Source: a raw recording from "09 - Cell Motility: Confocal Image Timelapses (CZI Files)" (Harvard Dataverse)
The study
Live cells with a constitutive red reporter were imaged hourly in hydrogels (3D culture inferred) for motility tracking. Species, cell type and gel composition are not stated. Conditions are Control, Stiff and CondMed (inferred: untreated, stiffened gel, conditioned medium), each with three gels and three fields per gel, in four sessions.

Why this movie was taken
It is one routine field (CondMed, gel 2, field 2), not chosen for any event. Left, grey: red reporter, maximum projection of 27 planes (nominal step 5.67 µm), so depth is lost. Right: the same signal in red over brightfield (grey, middle plane only), which the authors used to track gel drift. Each panel is the same 639 µm field, 1.07 µm/pixel, 10x/0.30. 9 frames, 1 h apart, labelled hours 37-45 (file clocks suggest about 2 h later); hour 0, treatment time and dose are unknown. Fluorescence is lightly smoothed, gamma 0.65, with the brightest parts saturated; contrast is fixed within the movie. Drift in xy and focus is uncorrected: motion shared by the whole field is gel or stage drift, and cells may brighten or fade by crossing the imaged depth. Lack of red does not mean lack of reporter. Large round outlines in brightfield are unidentified.

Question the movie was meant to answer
Do individual cells move or change shape over 8 h, beyond any motion shared by the whole field?

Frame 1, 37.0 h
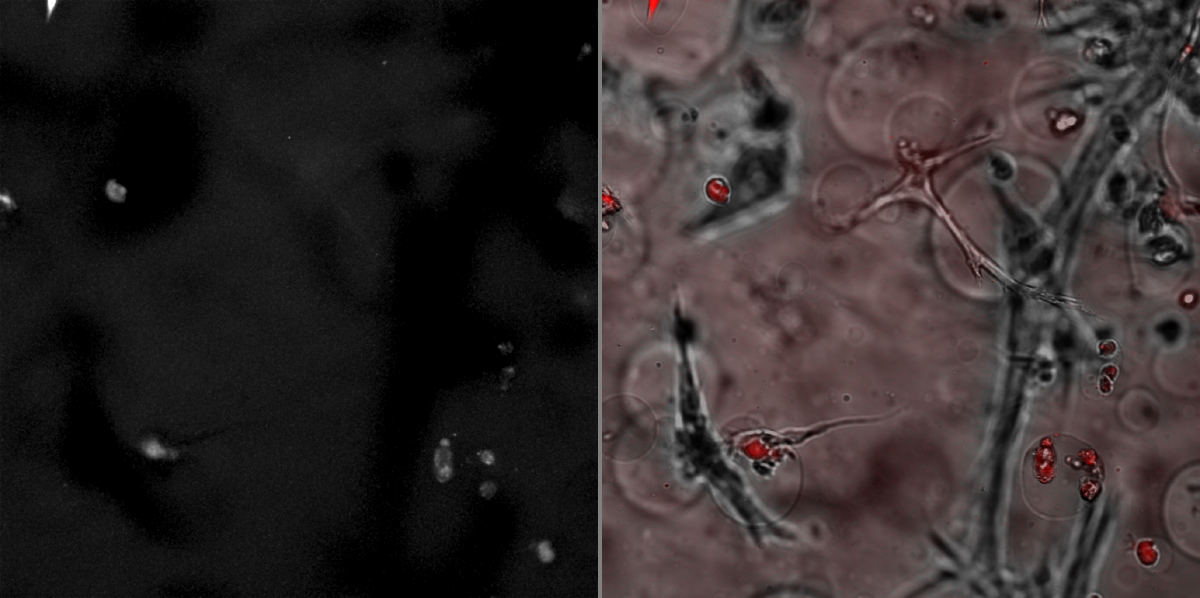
The system is a set of living, reporter-expressing cells, probably embedded in a hydrogel, where a cell can move only by squeezing through the network, degrading it, or following gaps. In synthetic 3D gels, fibroblasts are elongated and multipolar with adhesion-rich protrusion tips, while rounded tumour cells can move by blebbing and cortical contraction (PMC3857815). The conditioned medium presumably supplies secreted factors that could alter this behaviour; hourly imaging tests whether individual cells move or reshape beyond gel drift.

At 37 h the population is already mixed. One cell has a compact, reporter-bright body beside a dark strand. A thin process of roughly 130 µm leaves the same spot, but it stands out darker than the diffuse signal, so it may belong to an unlabelled neighbour. A branched structure with three long arms looks like a widely spread cell or joined cells, but its reporter barely exceeds the surrounding haze. Other reporter-positive cells are round, and some are granular and clustered within a round outline; they may be confined, poorly adherent or dying. The thick strands and a dark, angular body next to one round labelled cell reduce the diffuse signal and taper to points, so they are probably spread cells or cell bundles away from the focal plane. One frame cannot tell active protrusion from a stable shape.

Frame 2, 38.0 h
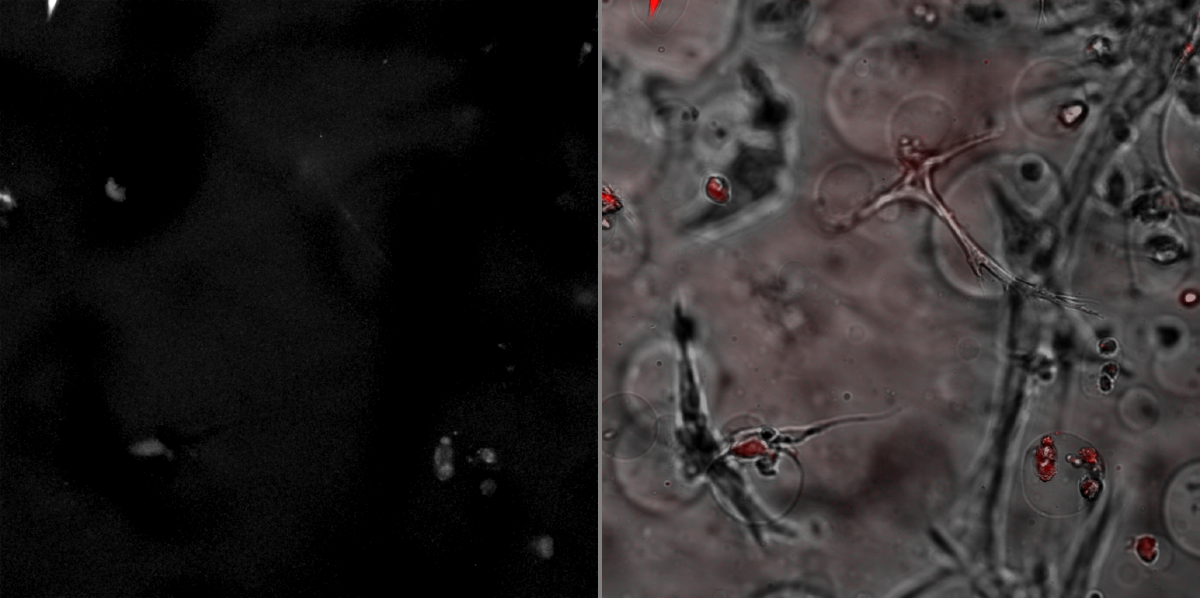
Most cells hold their positions over this hour, but the polarized cell is reaching out. Its reporter-bright body flattens and elongates, its centre shifts about 7 µm toward the dark strand, and a thin process about 40 µm long now runs from that end onto the strand, while a curved, faintly labelled arm trails on the other side. Actin-driven protrusion at one end with tension along the axis would produce this; the whole field drifted less than 2 µm. The round cell beside the dark angular body stays put, its outline slightly more oval. The branched structure's three arms barely change, and one shows faint reporter above the lowered haze, supporting a stably spread living cell.

The three small bodies beside the thick strand lose nearly all their reporter while their outlines soften only slightly. Protein leakage could do this, but so could the cells leaving the imaged depth. The falling haze is not a useful guide: it also falls this hour in an untreated gel whose cells keep their signal.

Near the strand by the branched structure, a rounded unlabelled body shifts about 30 µm relative to the gel while the round outline around it stays in place. Focus cannot cause a sideways jump of that size, so this is real movement, probably of a rounded, weakly attached cell, though its identity is unproven.

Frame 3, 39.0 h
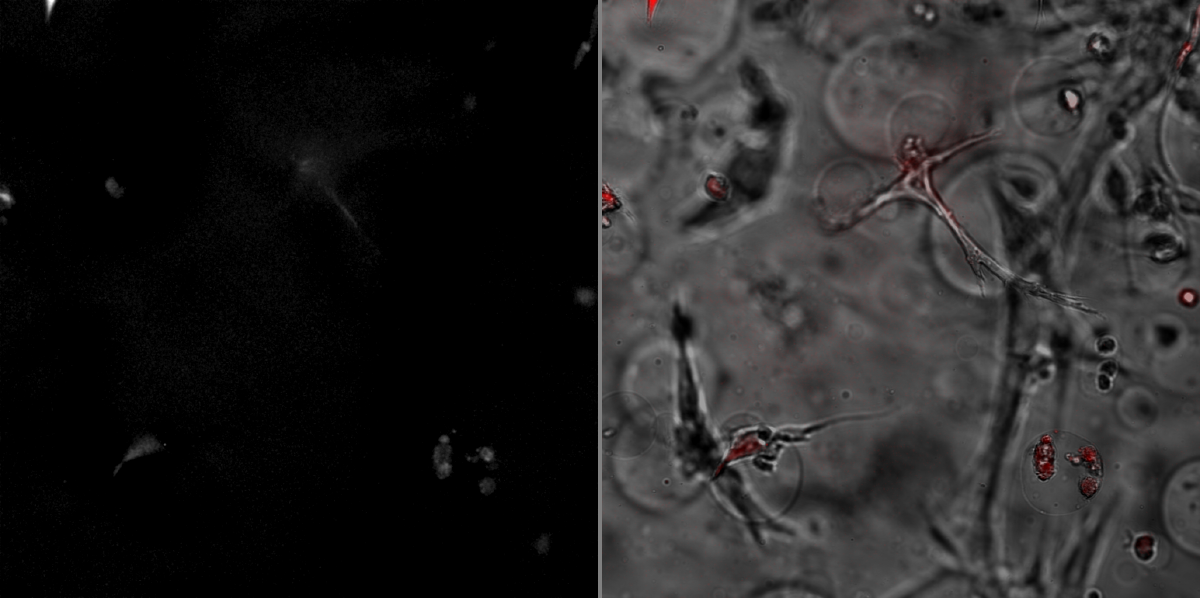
The polarized cell pushes further onto the dark strand. Its reporter-filled body changes from a flat oval to a wedge, its centre advances another 7-9 µm, and the thin process of an hour ago is now a thick, reporter-filled taper reaching roughly 25 µm, while the curved labelled arm on the opposite side is gone. Nearby gel features hold position, so gel drift cannot explain the change. Filling the front while withdrawing the rear fits actomyosin pulling cytoplasm along a new adhesion on the strand. The long thin process is almost unchanged and carries no clear reporter, so it may belong to an unlabelled neighbour.

The branched structure keeps its three arms, but reporter now stands out in its hub and along one arm, supporting living cytoplasm. The round cell beside the dark angular body stays put, as do the clustered cells. It dims and loses sharpness, as does a compact cell near the cluster, which favours a depth shift over declining health or bleaching.

Two other bodies move. The lower compact cell at upper right has climbed about 20 µm in two hours inside its stationary round outline while changing shape, so it is motile or poorly held. The rounded body near the strand shifts about 20 µm again and elongates, though it is less distinct.

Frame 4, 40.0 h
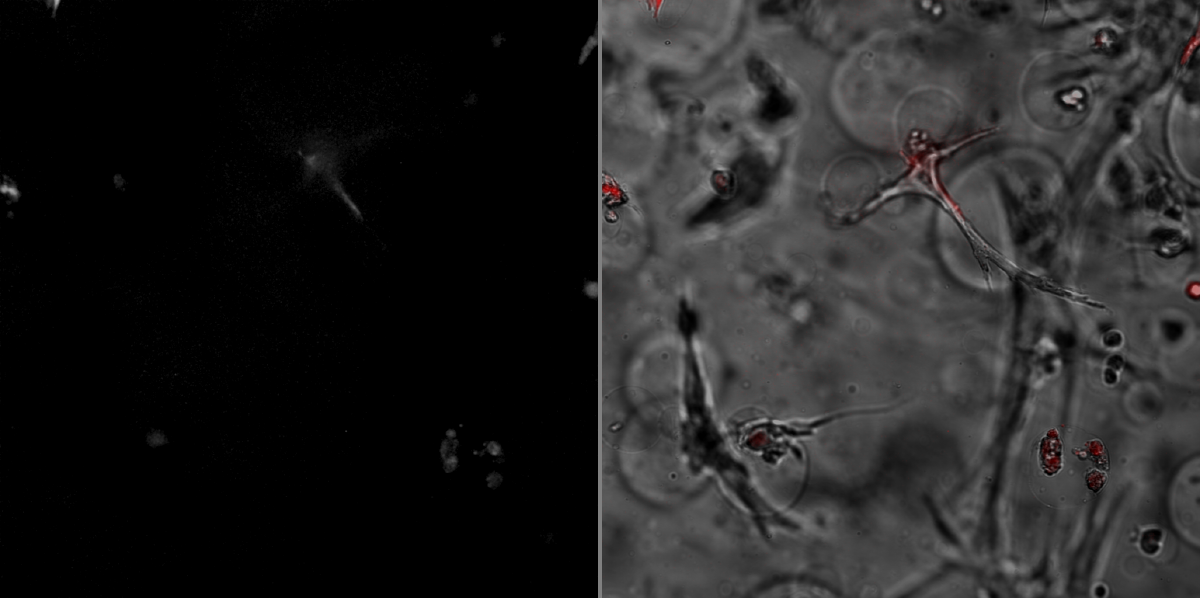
The polarized cell has withdrawn its reach. The taper on the dark strand is gone, and the reporter fills only a small, dim, rounded body whose centre lies about 10 µm back, near where it was at 37 h once the roughly 9 µm whole-field drift is discounted. A stub also reappears on the opposite side. Release of the front adhesion followed by actomyosin recoil would do this, so the protrusion probably lasted only an hour or two. The dimming need not mean leakage or death, because the cell and its neighbouring process are also losing sharpness together.

The compact cell near the cluster loses its last reporter and blurs at the same time, and the clustered cells dim more slowly. In two other fields of this gel some cells fade this hour while others brighten, but cells in an untreated gel stay nearly constant; a slow depth shift of this gel therefore fits better than bleaching.

The dark angular body beside the round cell begins to shorten, from about 115 to 105 µm, its centre moving about 13 µm away from its upper neighbour, as if a spread cell were pulling in an edge.

The branched structure keeps its arms, with brighter reporter in its hub and proximal arm. The signal stops partway along that arm, so either an unlabelled cell adjoins it or the rest lies outside the imaged depth.

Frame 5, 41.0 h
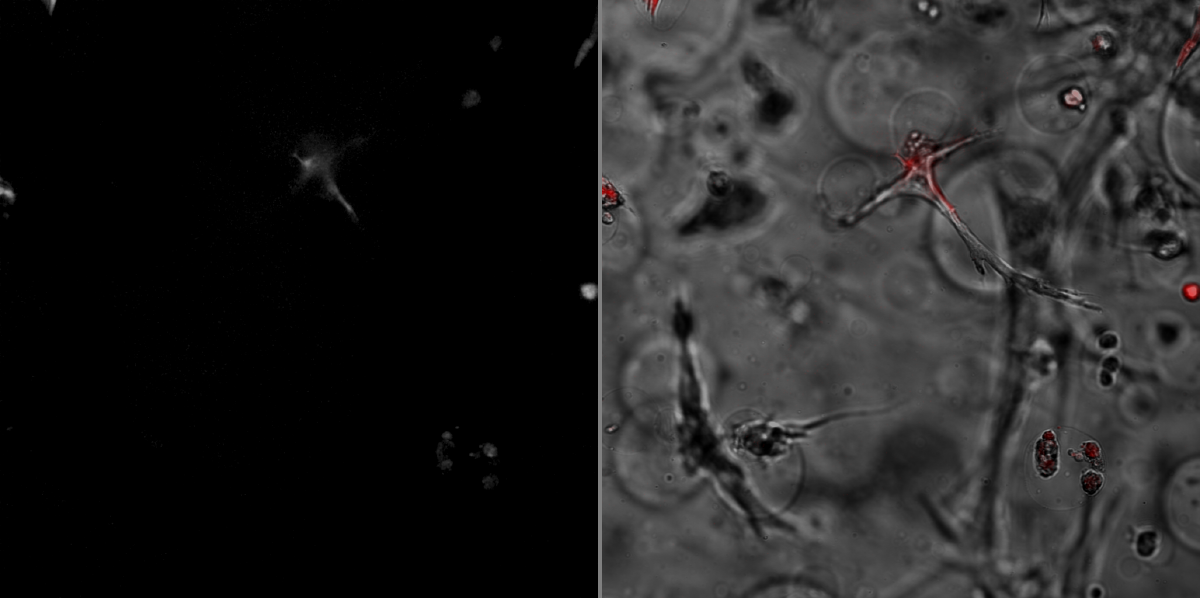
A large spread cell, or cell group, appears to be letting go: the dark angular body beside the round cell shortens from about 105 to 91 µm, its centre shifts about 18 µm relative to the gel, and the link to its upper neighbour is no longer visible. The neighbour and the round cell stay in place, so neither drift nor focus alone moves it. Release of one end followed by actomyosin contraction is the likely cause; it is out of focus, so its limits are approximate.

The polarized cell no longer shows detectable reporter. Its site holds one compact, granular body, and the ragged lobes that stuck out below it at 40 h are gone. Further rounding or damage could do this, but the site is also drifting out of focus, so death is not shown. The long process keeps its course, favouring an unlabelled neighbour as its owner.

Reporter rises elsewhere: both compact cells at upper right brighten from barely detectable levels, as does a round cell at the right edge.

The branched structure stays anchored with a stronger reporter in its hub, while a thin forked side spur on its long arm becomes a blunt stub, roughly 15 µm shorter. The arm beside it stays sharp and drift is only about 5 µm, so this is probably local retraction, as adhesions release and actin disassembles, though a fine tip could have left focus.

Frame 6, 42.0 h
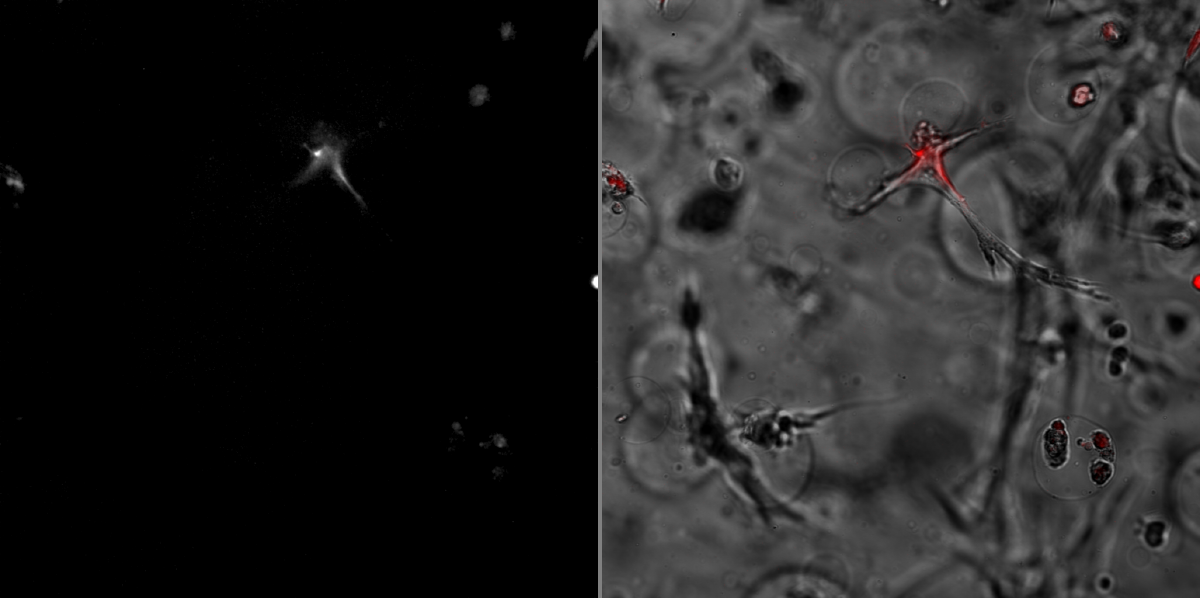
The detached dark body beside the round cell keeps contracting: it shortens from about 91 to 73 µm, becomes rounder, and its centre shifts another 28 µm relative to the gel, the largest step so far. The round cell and the upper dark neighbour stay put, so this is probably a spread cell or cell group pulling toward its remaining attachment, with cortical tension rounding it up.

The branched structure stays anchored while its reporter stands out more: signal peaks in a tight hub spot, now reaches into the left arm, and still stops partway along the long arm. Cytoplasm thickening at the hub as arms are put under tension could do this, but so could a slow move of the hub into the imaged depth, although it stays sharp in the middle plane. Better detection is unlikely, because cells in an untreated gel do not brighten this hour. Arm positions follow the whole-field shift of roughly 15 µm, so this is not migration.

The side spur on the long arm is forked again with a fine tip, so its retraction at 41 h was either quickly reversed or a focus effect.

The granular body at the polarized cell's site now bulges into round, refractile beads and lacks reporter. Blebbing or vacuolation could look like this, but focus is changing there too. The clustered cells dim but hold position.

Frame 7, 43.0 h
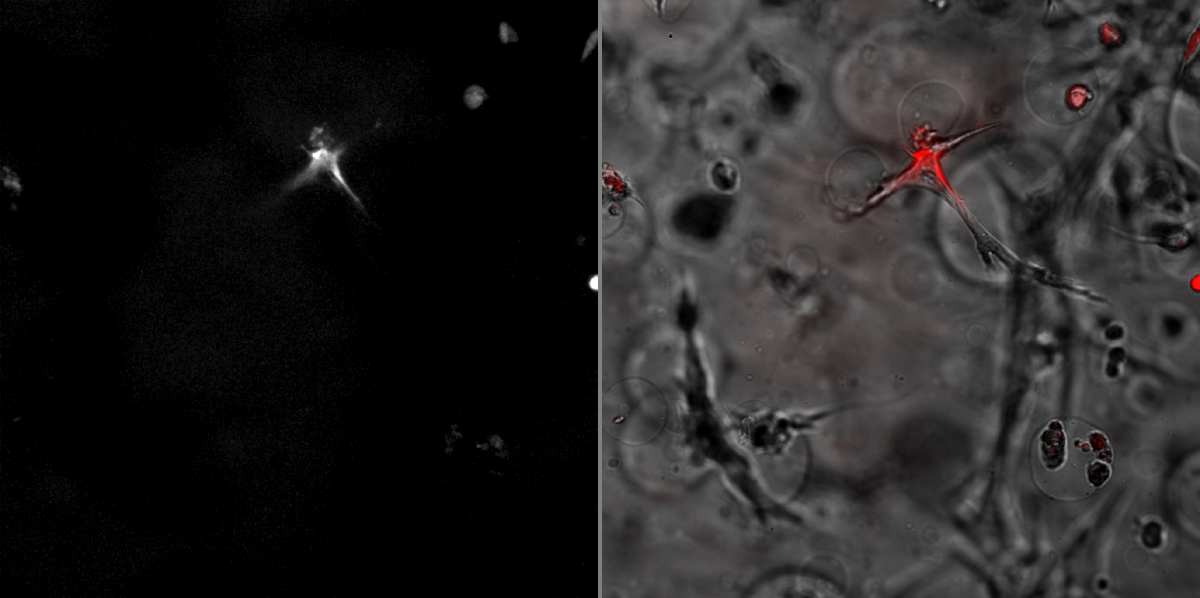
The branched structure's reporter-positive cell stays anchored, and its labelled cytoplasm can now be followed from the hub along most of the left arm, while signal still fades partway down the long arm. One spread cell probably forms the hub and left arm. Rising expression is not needed: both compact cells and the round cell at the right edge brighten too while the clustered cells stay dim, and two other fields of this gel show the same split. Cells in an untreated gel change little as haze returns, so a gel-wide depth shift is a better explanation than improved detection.

The beaded cap on the hub now carries reporter in separate lobes. They could be membrane blebs from the spread cell or a small labelled neighbour; blebbing alone would not mean death, as the arms persist. The lower compact cell at upper right changes from ragged to round and evenly filled, suggesting cortical rounding or a new focal level.

The contracting dark body beside the round cell is nearly round, about 63 µm long, and has slowed to about 8 µm this hour. Since 39 h its centre has moved roughly 60 µm, so contraction has displaced it clearly beyond gel drift. That is retraction of a spread body rather than directed migration.

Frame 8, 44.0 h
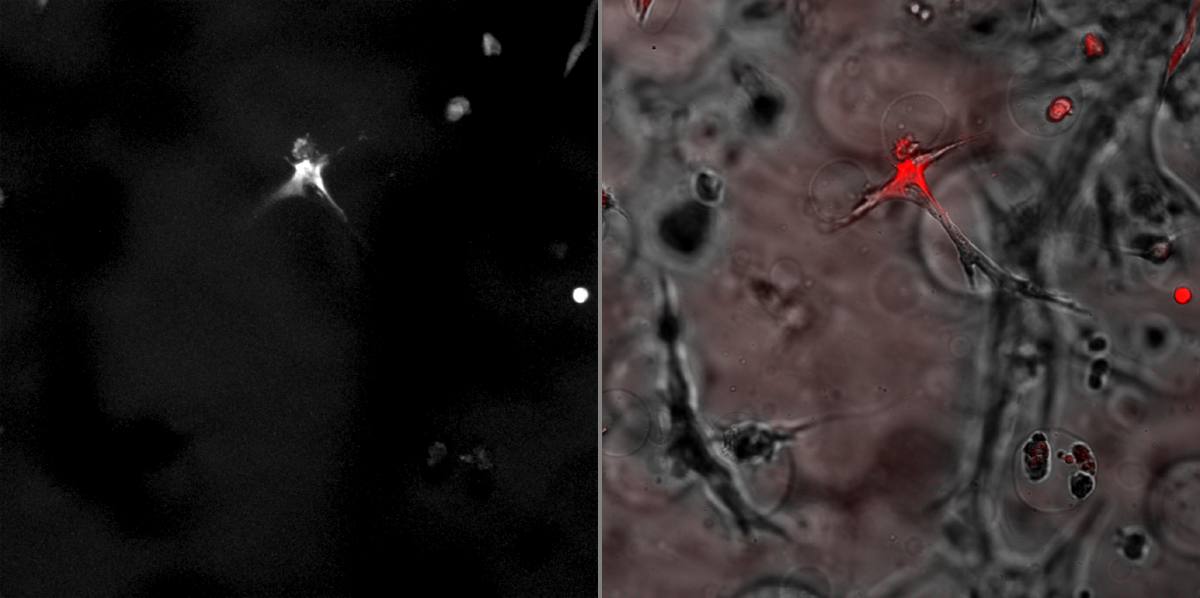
The branched structure's reporter-positive cell remains stably spread: its hub reporter is broader and brighter, but the arms keep their lengths and junctions after discounting a shared field shift of about 22 µm. Integrin adhesions probably hold the arms under balanced actomyosin tension. The brighter hub may reflect cytoplasm gathering there or more of the cell entering the imaged depth. The rising diffuse signal does not favour better detection, since haze also rises in an untreated gel whose cells barely brighten.

The dark body that rounded up beside the round cell is now steady, about 60 µm long and in place relative to the gel, so its contraction has run to completion and it has not respread.

The lower compact cell at upper right changes from round and evenly filled to an uneven oval, so its rounding was short-lived or a focal effect. The beads at the polarized cell's former site become less distinct within a ragged, unlabelled body, and the long process beside it blurs as well, so lost focus explains at least part of this. Haze returns except around the thick strands, strengthening the case that they shade or exclude signal. A reporter-positive spindle cell at the upper right edge is exposed more fully by drift, not shown to be migrating.

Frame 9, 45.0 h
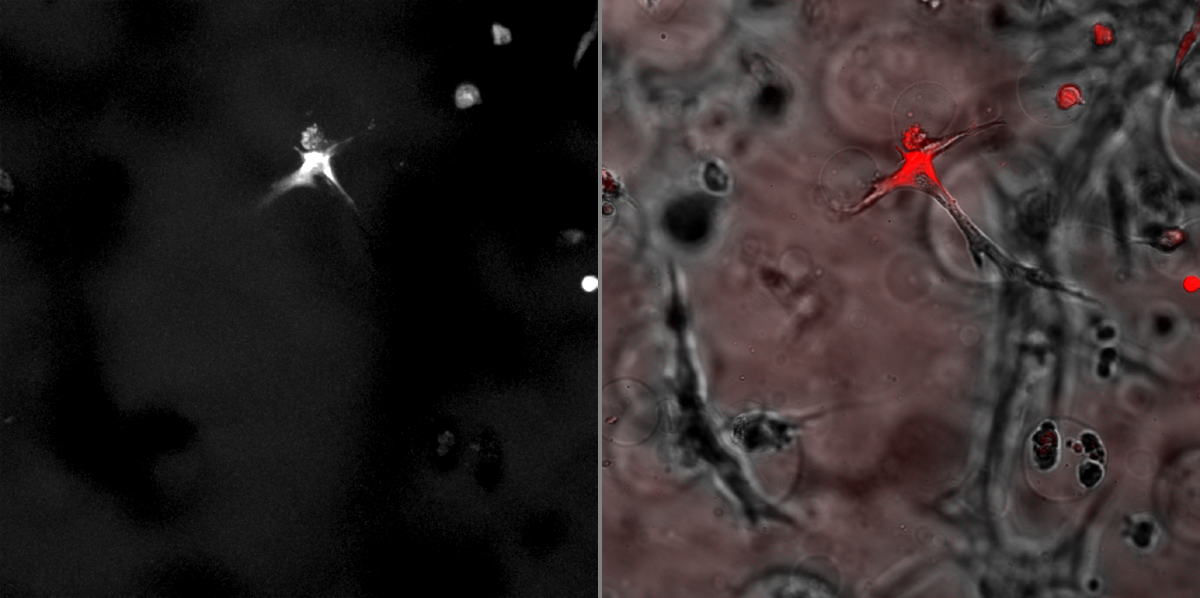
The branched structure's reporter-positive cell ends the movie still anchored: after a shared shift of about 15 µm is discounted, its hub and main arms keep their arrangement. In the long arm, labelled cytoplasm tapers along one edge while granular, unlabelled material runs beside it from the hub outward. This could be two cells overlapping side by side, but one cell lying partly outside the imaged depth, or with uneven cytoplasm, would look similar. The beaded cap is rounder and more tightly lobed, so it remains either blebbing membrane or a small damaged neighbour.

The side spur shortens by roughly 10 µm, but it has shortened and recovered before, so this is either local protrusion turnover or focus. The lower compact cell at upper right is round again yet keeps its small nub; repeated shape changes fit cortical contraction or changing focal level. The dark body beside the round cell stays rounded. The body at the polarized cell's site remains unlabelled and in place.

Across the eight hours cells reshape, one spread body retracts by tens of micrometres, and small rounded bodies shift within their surroundings, but no labelled cell migrates persistently. Spread, labelled cells also stay anchored in two untreated fields, so nothing here can be attributed to conditioned medium.

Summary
In this presumed 3D gel, spread cells appear held in place by adhesion and tension, while compact cells sit confined or weakly attached. These mechanisms are inferred from other cultures. One polarized, reporter-bright cell beside a dark strand sent out a thin process at 38 h, filled it as a taper by 39 h and withdrew it by 40 h. By 41 h its reporter was undetectable and its site held a granular body, beaded at 42 h; because the site was also leaving focus, death is not shown.

A large, defocused angular body, probably a spread cell or cell group, detached from its neighbour around 41 h and rounded up by 43 h. The branched structure kept its hub and arms throughout, while its hub reporter rose from near haze level to saturation. Both compact cells at upper right and a round cell at the right edge also rose; the round cell beside the dark body, the polarized cell and the small bodies by the strand lost their reporter, and the clustered cells lost most of theirs.

Haze fell and recovered in every field examined, including untreated gels, so it says nothing about these cells. Diverging reporter, by contrast, appeared in all three fields of this gel but little elsewhere. A slow depth shift of the gel through the imaged planes is the likeliest cause, although the hub stays sharp throughout, which this does not fully explain.

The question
Yes, in part: some cells change shape or position beyond shared drift, but no labelled cell migrates persistently. The dark body shortened from about 115 to 63 µm between 39 and 43 h, its centre moving roughly 60 µm while its neighbours stayed put. The polarized cell's body advanced about 15 µm from 37 to 39 h and sprang back about 10 µm by 40 h. A compact cell at upper right shifted about 20 µm within its round outline from 37 to 39 h, then partly returned. A rounded unlabelled body near the strand shifted about 30 µm from 37 to 38 h and was lost to view by 41 h. The branched structure keeps its arrangement, with only ambiguous changes at its spur. Hourly, projected images cannot exclude movement in depth or brief excursions. Spread, labelled cells also stayed anchored in two untreated fields, but so few cells cannot test an effect of conditioned medium.

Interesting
First, a large spread body releases one end and rounds up over about four hours. I am confident that it retracts, but not whether it is one cell, or whether contraction or lost adhesion came first. Depth-resolved imaging with actin and adhesion markers would test it.

Second, reporter rises in some cells and falls in others, and labelled cytoplasm tapers along the long arm beside granular, unlabelled material (43–45 h). In another field of this gel, reporter leaves a cell's arms before its body while its outline persists, as if an optical section swept through it. Depth shift is therefore likelier than protein loss or gain, and two cells sharing the arm is only a low-confidence reading. The unprojected stacks, with membrane and nuclear stains, would decide.

Third, the hub's beaded cap gains reporter in separate lobes by 43 h and becomes rounder by 45 h, while the arms persist. It could be blebbing membrane, a dying neighbour or debris being engulfed. I am confident of the lobes, not their identity. Minute-scale 3D imaging with annexin V and a membrane marker would distinguish these.

